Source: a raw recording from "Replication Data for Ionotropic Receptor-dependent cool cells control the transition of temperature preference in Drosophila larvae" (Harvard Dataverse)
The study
The authors examine temperature sensing in Drosophila larvae at two ages, using calcium imaging, optogenetics and behaviour, with a focus on the dorsal organ cool cells (DOCCs), three sensory neurons per side of the head, each with a dendrite bulb.

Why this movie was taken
It is one of 21 recordings made to compare DOCC calcium signals at 72 and 120 h after egg laying. This is a live 72 h (early third instar) larva, Ir21a-Gal4;UAS-GCaMP6m, its head held in PBS between slide and coverslip. Grey is GCaMP6m fluorescence (brighter when calcium rises) in DOCCs, plus background that is probably autofluorescence; not all DOCCs need be in view. Airyscan confocal, single panel, each frame a maximum projection of a z-stack; 0.298 µm per pixel, 86 frames, 2.49 s apart, 0 to 212 s. Nominal protocol: about 26 °C for 0-30 s, then cooling towards 14 °C at 30-60, 90-120 and 150-180 s (about frames 13-25, 37-49, 61-73), each followed by 30 s of rewarming. The actual temperature trace is unknown and may be offset by several seconds. There is slight blur, fixed contrast with gamma 0.7, and no motion correction, so movement or focus shifts can also change brightness.

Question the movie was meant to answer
Does fluorescence in the labelled neurons change over the temperature cycles and, if so, when, in which parts, and how similarly from cycle to cycle?

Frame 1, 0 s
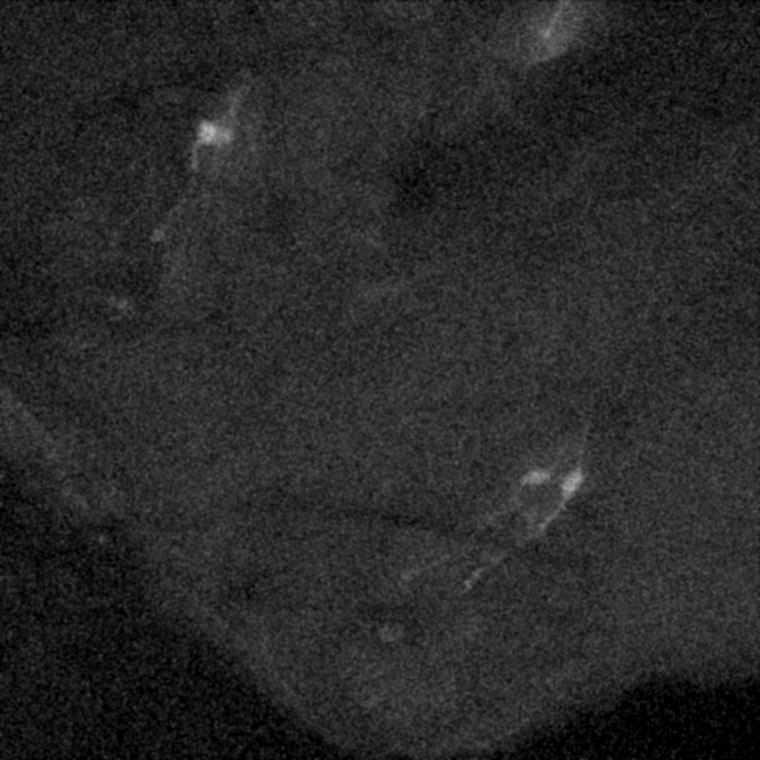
The dorsal organ cool cells are paired thermosensors of the larval head, each with a soma in the dorsal organ ganglion, a dendrite running forward to a bulb, and an axon projecting back to the brain. Other work shows that they respond to falling temperature and quieten on warming, and that cool-evoked depolarisation of the bulb needs the ionotropic receptors Ir21a, Ir25a and Ir93a (PMC4851551, PMC5052030). Cooling should depolarise the cell, and calcium entering through the receptors or voltage-gated channels would raise GCaMP6m fluorescence. Three cooling and rewarming cycles will test whether that happens here, in which compartments, and how repeatably.

Now, nominally at 26 °C, the neurons appear to be at a low calcium baseline, although one frame cannot establish a resting level. Two groups lie on opposite sides of the head: one has two distinct somata, the other a compact pair or lobed soma, so all three cells per side are not resolved. Thin dendrites run toward the head tip and some end in a faint swelling, probably the bulb, while fainter processes, probably axons, lead away. Small, weak spots still farther forward, one on each side, have no visible link to the dendrites and remain unidentified. The somata outshine the dendrites, which may reflect their larger volume of indicator rather than higher calcium. The diffuse glow deeper in the head is also unidentified.

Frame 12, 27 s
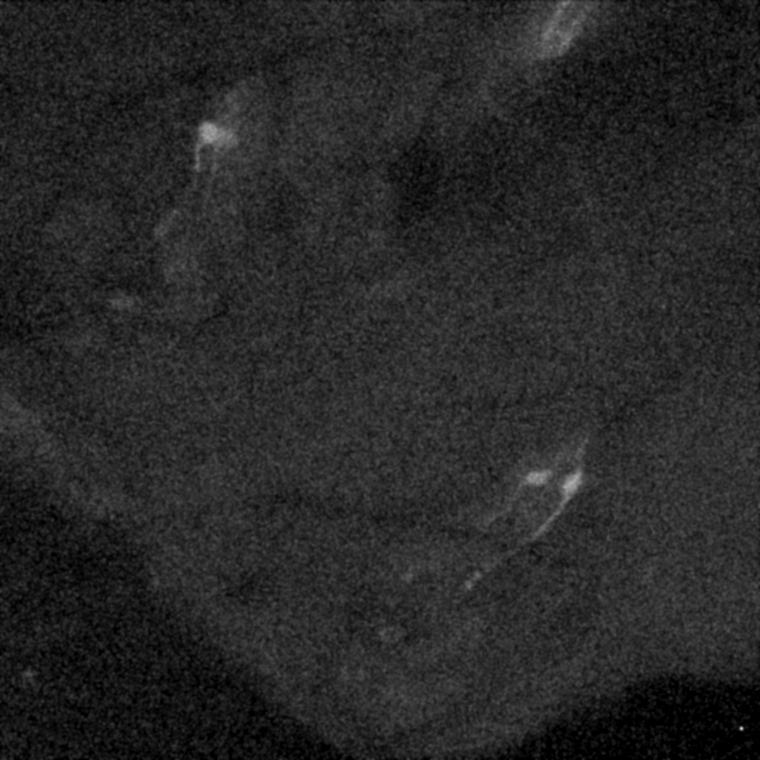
The cool cells hold a steady calcium level through the nominal 26 °C period, with no sustained rise or fall in the somata on either side and no clear brightening of the probable dendrite bulbs. This now supports the resting baseline that one frame could not establish. It fits sensors that, in other work, respond mainly to falling temperature, so with little cooling the Ir21a-dependent conductance is probably only weakly active. Steady fluorescence does not mean silence, since low tonic firing could go undetected by GCaMP6m sampled every 2.5 s.

One dendrite in the group with two separate somata looks more continuous, while part of its neighbour has faded. In the opposite group, two fine processes now leave the soma cluster toward the head tip, favouring at least two cells there. Because the deeper unidentified glow also changes shape, slight head movement or a focus shift explains these differences better than calcium entering individual dendrites.

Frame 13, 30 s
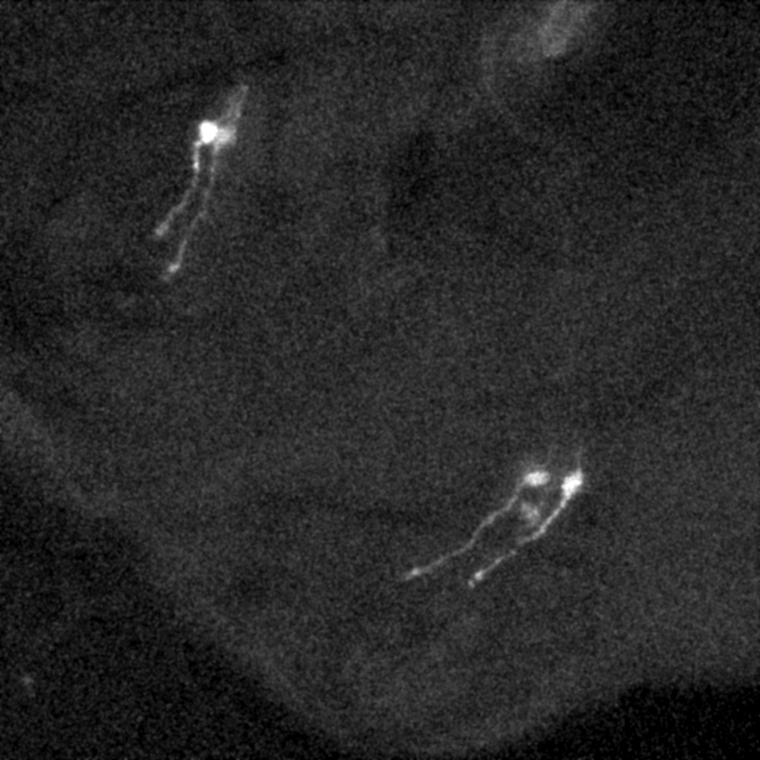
The cool cells on both sides of the head switch on together, about when cooling should begin. Within one 2.5 s interval, GCaMP6m rises in the somata, along the dendrites and at their swollen tips, so calcium is probably entering across much of each cell. Cooling probably opens the Ir21a-dependent conductance at the bulbs, and depolarisation then recruits voltage-gated channels elsewhere. The frame interval is too coarse to show that order.

The response is unequal. One soma on each side already reaches the display limit, while its companion in the compact group rises less, confirming two cells there with a dendrite each. Between the dendrites on the other side, a faint rounded body may be a third soma that had no detectable signal before cooling. The deep glow softens, so a focus shift may contribute, but the somata brighten on both sides without a general rise in background, favouring calcium.

The dendrites end short of the weak forward spots, which fade as the cells light up, so those spots are probably not these cells' bulbs.

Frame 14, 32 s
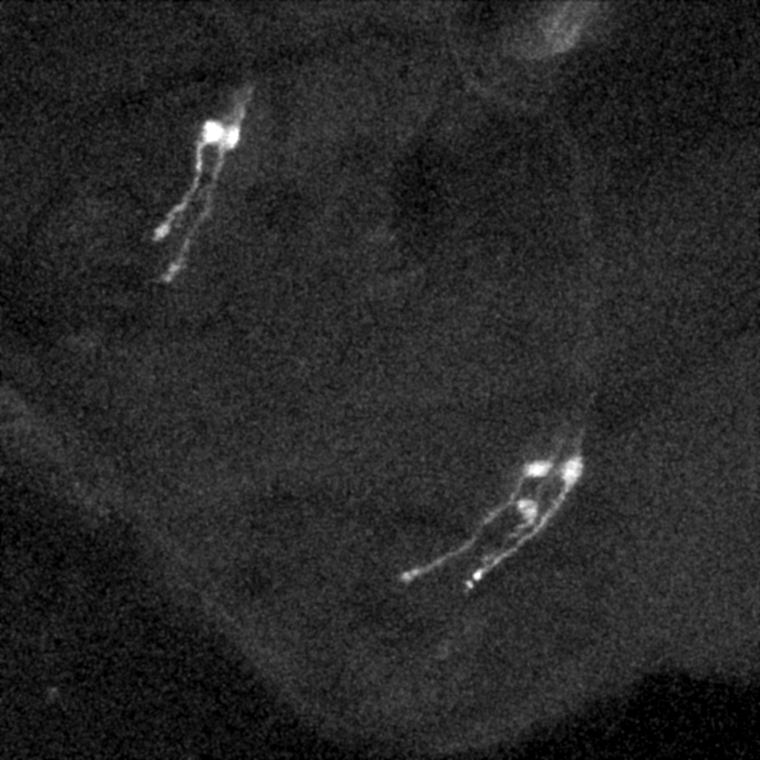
The cool cells are still loading with calcium, and the cells that lagged are catching up. In the compact pair, the dimmer soma now nearly matches its neighbour, so part of the inequality at 30 s was probably timing or rate of rise rather than a weaker cell, although both somata now contain clipped signal. On the other side, the faint rounded body brightens into a clear third soma with a process heading forward beside its neighbour's dendrite, so all three cells are probably visible there.

The dendrite tips brighten unevenly. Two small spots at one ending gain more than the shaft behind them, as expected if calcium enters near the bulb, where other work records Ir21a-dependent depolarisation (PMC5052030). The spots could be parts of one bulb or the endings of two neighbouring cells.

The axons appear to carry the response too. Behind the spaced group a thin arc, barely traceable at 27 s, now runs deep across the head toward the diffuse glow, as expected for axons heading to the brain.

The deep glow has sharpened and the somata have shifted slightly, so focus may exaggerate the third cell's rise, but brightening on both sides still favours calcium.

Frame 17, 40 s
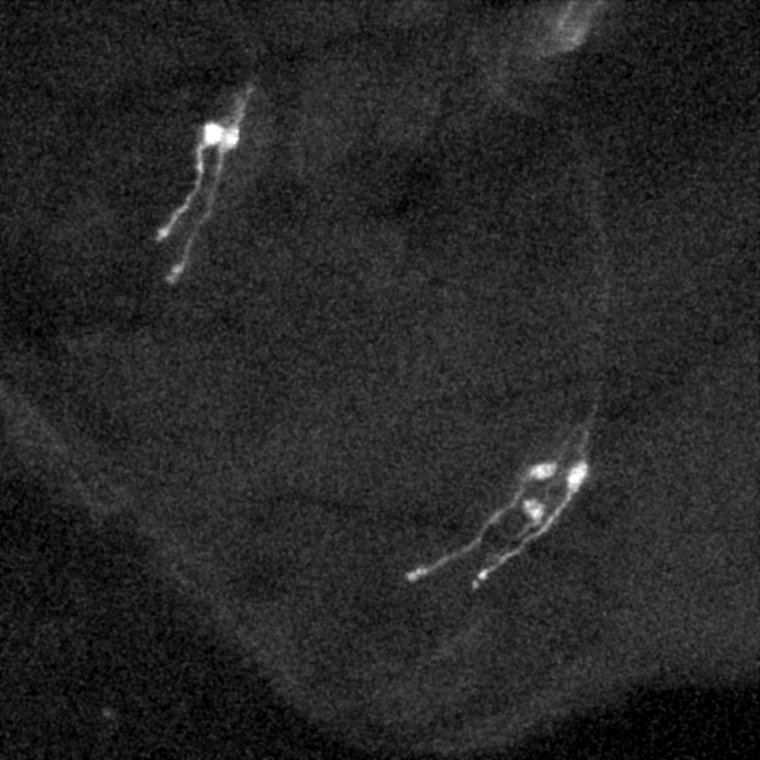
The cool cells have moved from a fast calcium rise to a sustained response. All five visible somata stay well above baseline with little further gain, while nominal cooling continues. Calcium entry is probably now roughly balanced by extrusion and buffering, with the receptors kept active by the falling temperature. The brightest soma of the compact pair is at the display limit, so changes near its peak could be hidden.

The third soma on the other side remains clear through these frames, which makes a passing focus change a weaker explanation for its appearance. Nearby, the paired spots at one dendrite ending stay bright until about 37 s, then dim by 40 s, the outer one to less than half, while their somata hold. That could be local calcium decline in the bulb, but the head has shifted and so small a structure easily leaves focus; the neighbouring dendrite's tip does not fade.

Behind these somata, fine processes converge into one strand. At 35 s it can be followed in a long arc across the head to a loop beside the deep glow, as expected for axons bundling toward the brain. It was barely traceable before cooling, so axonal calcium has probably risen with the somata.

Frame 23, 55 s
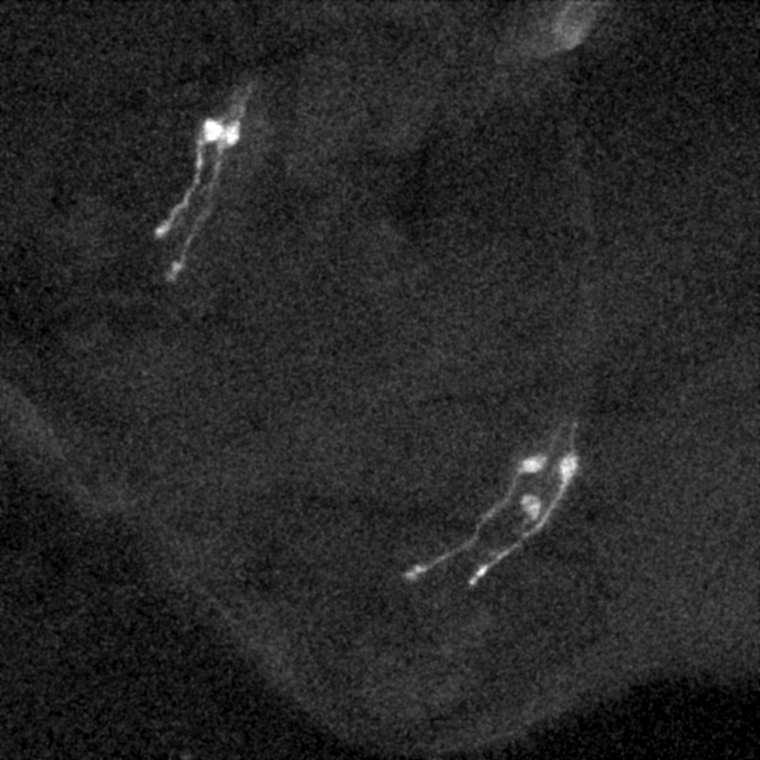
The cool cells hold their calcium response through most of the nominal cooling period, with a slow decline. All five somata remain well above the 26 °C baseline at 55 s, but the three more widely spaced cells have lost roughly 10 to 15% of their early plateau, with no second rise. A plateau this long suggests continuing entry, probably because cooling keeps the Ir21a-dependent conductance partly open, with extrusion nearly matching influx. Slow GCaMP6m decay smooths the signal but is unlikely to sustain it alone for over 20 s. The sag could be early adaptation, slower cooling or focus drift. In the brightest soma of the compact pair the clipped area shrinks, so that cell is probably sagging as well.

The paired spots at one dendrite ending regain brightness by 42 to 45 s and the inner one stays bright, so their dimming at 40 s was more likely movement or focus than local calcium decline. Dendrites and tips therefore stay active alongside the somata. The axon arc is fainter than at 35 s but still traceable, so the axons probably remain loaded too.

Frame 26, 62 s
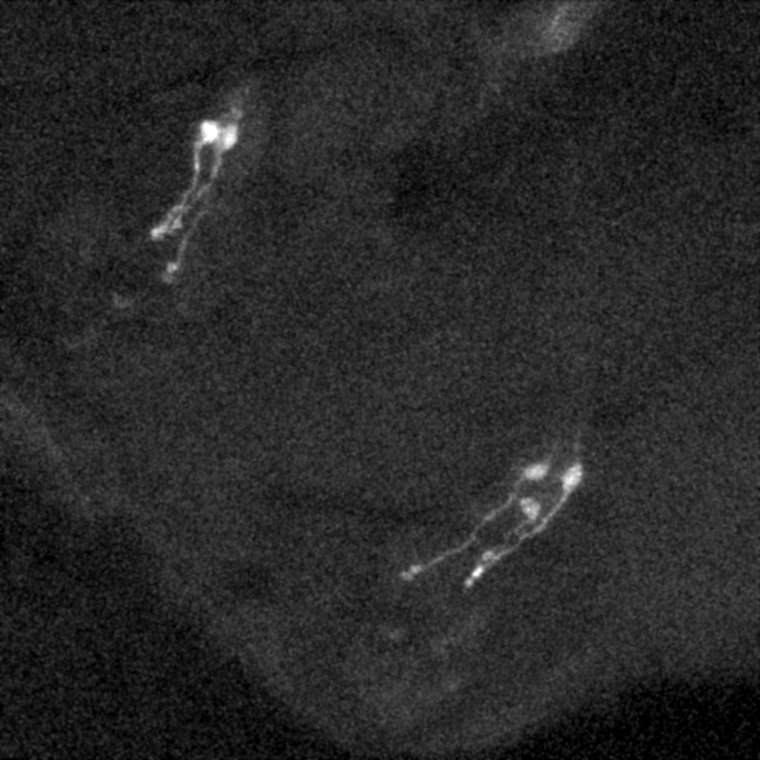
The cool cells still hold their calcium response as nominal rewarming begins. All five visible somata remain well above the 26 °C baseline at 62 s, continuing their slow sag without an abrupt, coordinated fall. Only about one frame has passed since the nominal switch, so the head may not yet be warming, or GCaMP6m may not have had time to decay after calcium entry slows. The long axon arc has meanwhile sunk into the background, though thin axons lose contrast easily.

The anatomy is clearer. From 57 to 62 s, a fine dendrite emerges from the third soma in the spaced group and runs beside its neighbour to a shorter, separate ending. This is the most anterior soma with the shortest dendrite, the features other work uses to identify the single B-type cool cell, which typically responds more slowly than the two A-type cells (PMC11459462). Its lag at 30 s fits that identity. The bright paired spots are more likely parts of the neighbour's bulb. On the opposite side, a third ending appears between the two known dendrites, suggesting a third cell whose soma is hidden by the compact pair.

The weak forward spots reappear on both sides at the same time, so a focus shift explains these appearances better than newly recruited cells.

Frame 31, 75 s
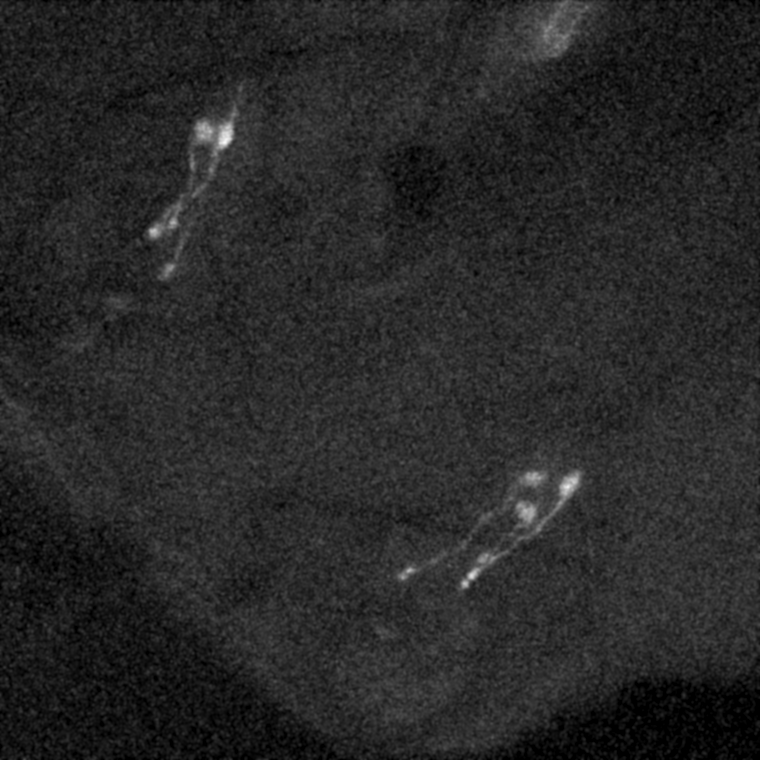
The cool cells are beginning to lose calcium about 10 to 15 s after nominal rewarming starts. GCaMP6m falls between 70 and 75 s, most in the formerly brightest soma of the compact pair, which is now dimmer than its neighbour. In the spaced group one soma loses about a third, a second somewhat less, and the anterior third soma still holds, while dendrite shafts weaken on both sides. Warming probably closes the Ir21a-dependent conductance, so extrusion now exceeds entry. The delay could combine late heating of the head with slow calcium clearance and indicator decay; clipping may also have hidden an earlier fall in the brightest soma.

The decline is therefore uneven, with one late cell on each side: the neighbouring soma of the compact pair and the anterior soma opposite. Cells may switch off at different rates, since the probable B-type cell is one of the late ones. The dendrite leaving the late compact soma can be followed to the short third ending, which strengthens the case that a third, probably B-type, cell lies there. But the deep glow sharpens and the compact group's axon strand becomes crisper as the fall proceeds, so a focus shift probably contributes.

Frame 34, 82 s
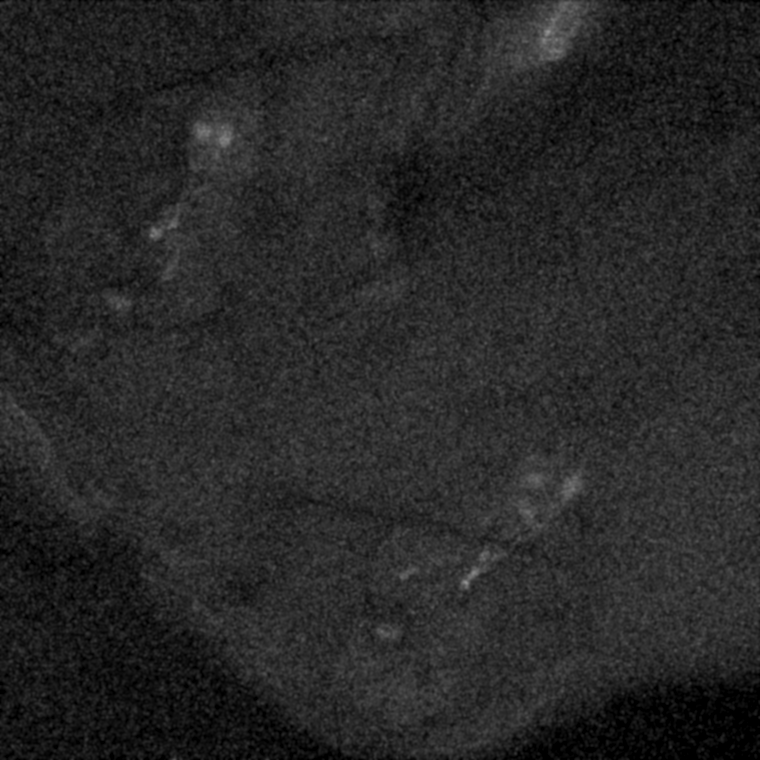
The cool cells switch off together, as expected if warming closes the Ir21a-dependent conductance and calcium extrusion overtakes entry. All five visible somata lose GCaMP6m signal in every frame from 75 to 82 s, a slower change than the one-frame onset. That rate probably combines gradual warming, calcium clearance and slow indicator decay. In the compact pair, the soma that had stayed bright falls to match its neighbour, so their difference at 75 s was mostly one of timing.

The shafts and the compact group's axon strand almost disappear, while some dendrite endings stay visible, still at nearly twice their level before cooling. Endings may clear calcium more slowly than somata, so this need not mean continued transduction.

The somata blur, so focus may exaggerate the loss, but the deep glow persists and the weak forward spots become clearer, which favours a real calcium fall. Three of the somata are already clearly dimmer than before cooling, the first sign that calcium, at least in the somata, may drop below its starting level.

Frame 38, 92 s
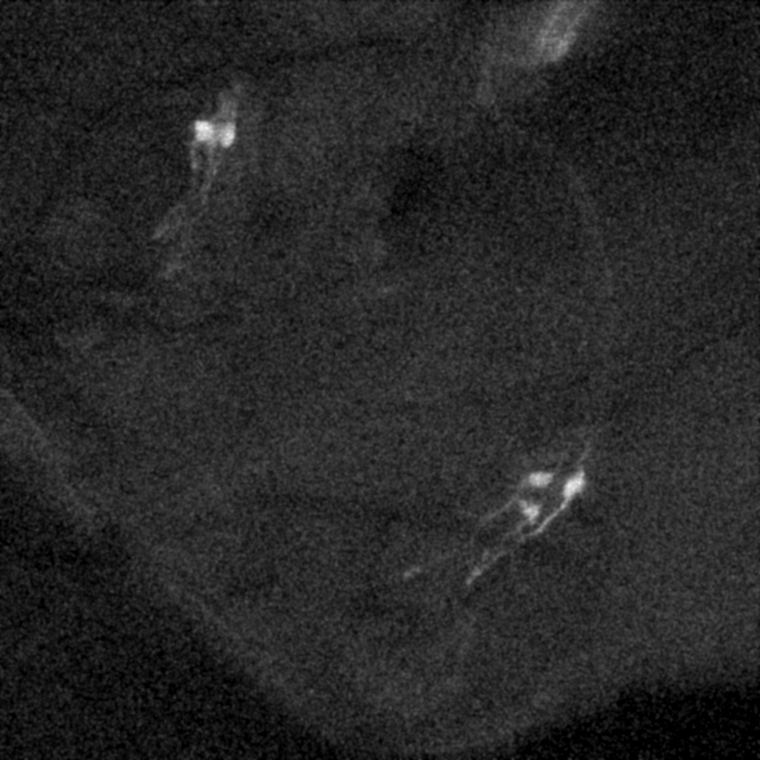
The cool cells finish switching off, then fire up again together as the second cooling should begin. From 82 to 90 s the somata keep dimming until they are barely detectable. The four that were visible at 0 to 27 s end at roughly a quarter of that starting signal, whereas the bulbs only return to their starting level. Warming may have suppressed tonic activity present at 26 °C. Defocus alone is a weak explanation, because the brightness summed over each whole group also falls below its start and the somata return crisp one frame later.

Within the next 2.5 s, GCaMP6m rises sharply in all five somata, the near parts of their dendrites and the axons, including the arc toward the deep glow. This repeats the abrupt onset of cycle one, with slow decay and fast rise, as expected if cooling quickly reopens the Ir21a-dependent conductance. The compact pair now rises almost equally and the third spaced soma appears at once, so the earlier staggering is not a fixed property of these cells.

The dendrite endings have hardly brightened yet. That need not mean they lag: each frame combines planes collected one after another, so a part imaged early in the stack could miss an onset that a part imaged later catches. The forward spots fade as at 30 s, so focus may also shift with temperature; the background does not rise.

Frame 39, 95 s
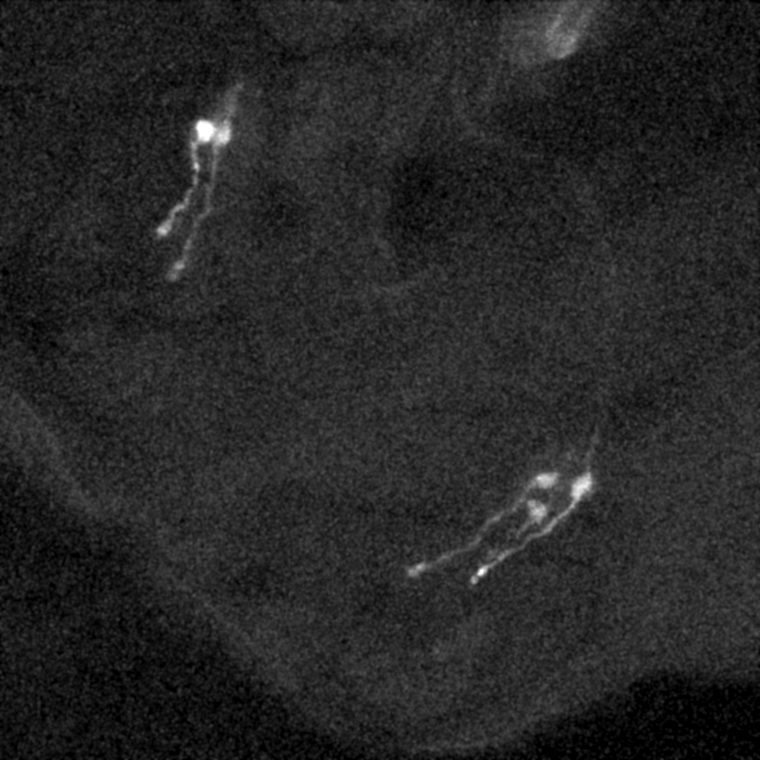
The cool cells carry their second response into the dendrites and bulbs, while most somata have already completed their fast rise. The three spaced somata change little from 92 to 95 s, but the dendrites on both sides become continuous and their swollen endings brighten strongly. The paired spots at one ending gain most, as they did one frame after the first onset, consistent with strong calcium entry at the bulb, where other work records Ir21a-dependent depolarisation (PMC5052030).

Bulb calcium need not lag the soma, however. The planes of each stack are collected in succession, the dendrites also sharpen and the head shifts, so scan order or focus could produce a one-frame delay.

In the compact pair, one soma climbs to the display limit while its neighbour gains only slightly. Their unequal response therefore returns after a nearly equal start, suggesting a difference in gain or indicator level as well as timing.

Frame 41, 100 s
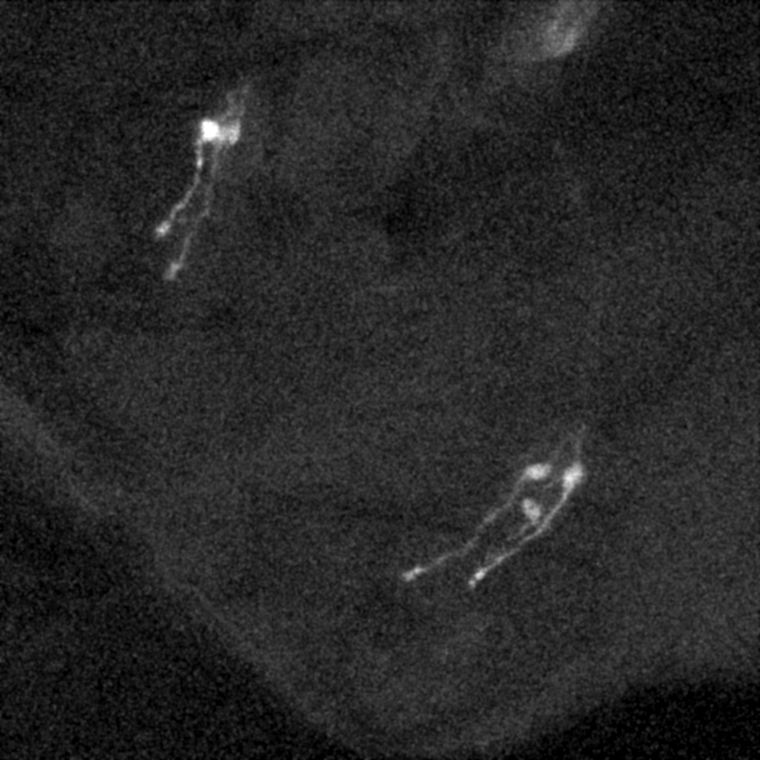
The cool cells have already settled into a second calcium plateau, lower than the first. From 95 to 100 s, all five visible somata stay bright with no further coordinated rise, so entry and extrusion are probably close to balance again within about 10 s of onset. The three spaced somata and the dimmer compact soma sit clearly below their levels at the same stage of cycle one, while the brightest soma is clipped in both. The cells may be less sensitive after the first cooling, or the head may be cooled less this time; bleaching or focus could also contribute, though the surrounding tissue has dimmed far less. The compact pair keeps its unequal response, with the neighbour clearly dimmer.

The axons are easier to trace at 100 s than at 97 s. In the spaced group, fine processes from two somata converge into one strand leading away from the dendrites, which strengthens the reading of axons bundling toward the brain.

The paired bulb spots dim slightly by 100 s, at a similar delay to their dip at 40 s. Local adaptation is possible, but movement again accompanies the change and remains the likelier cause.

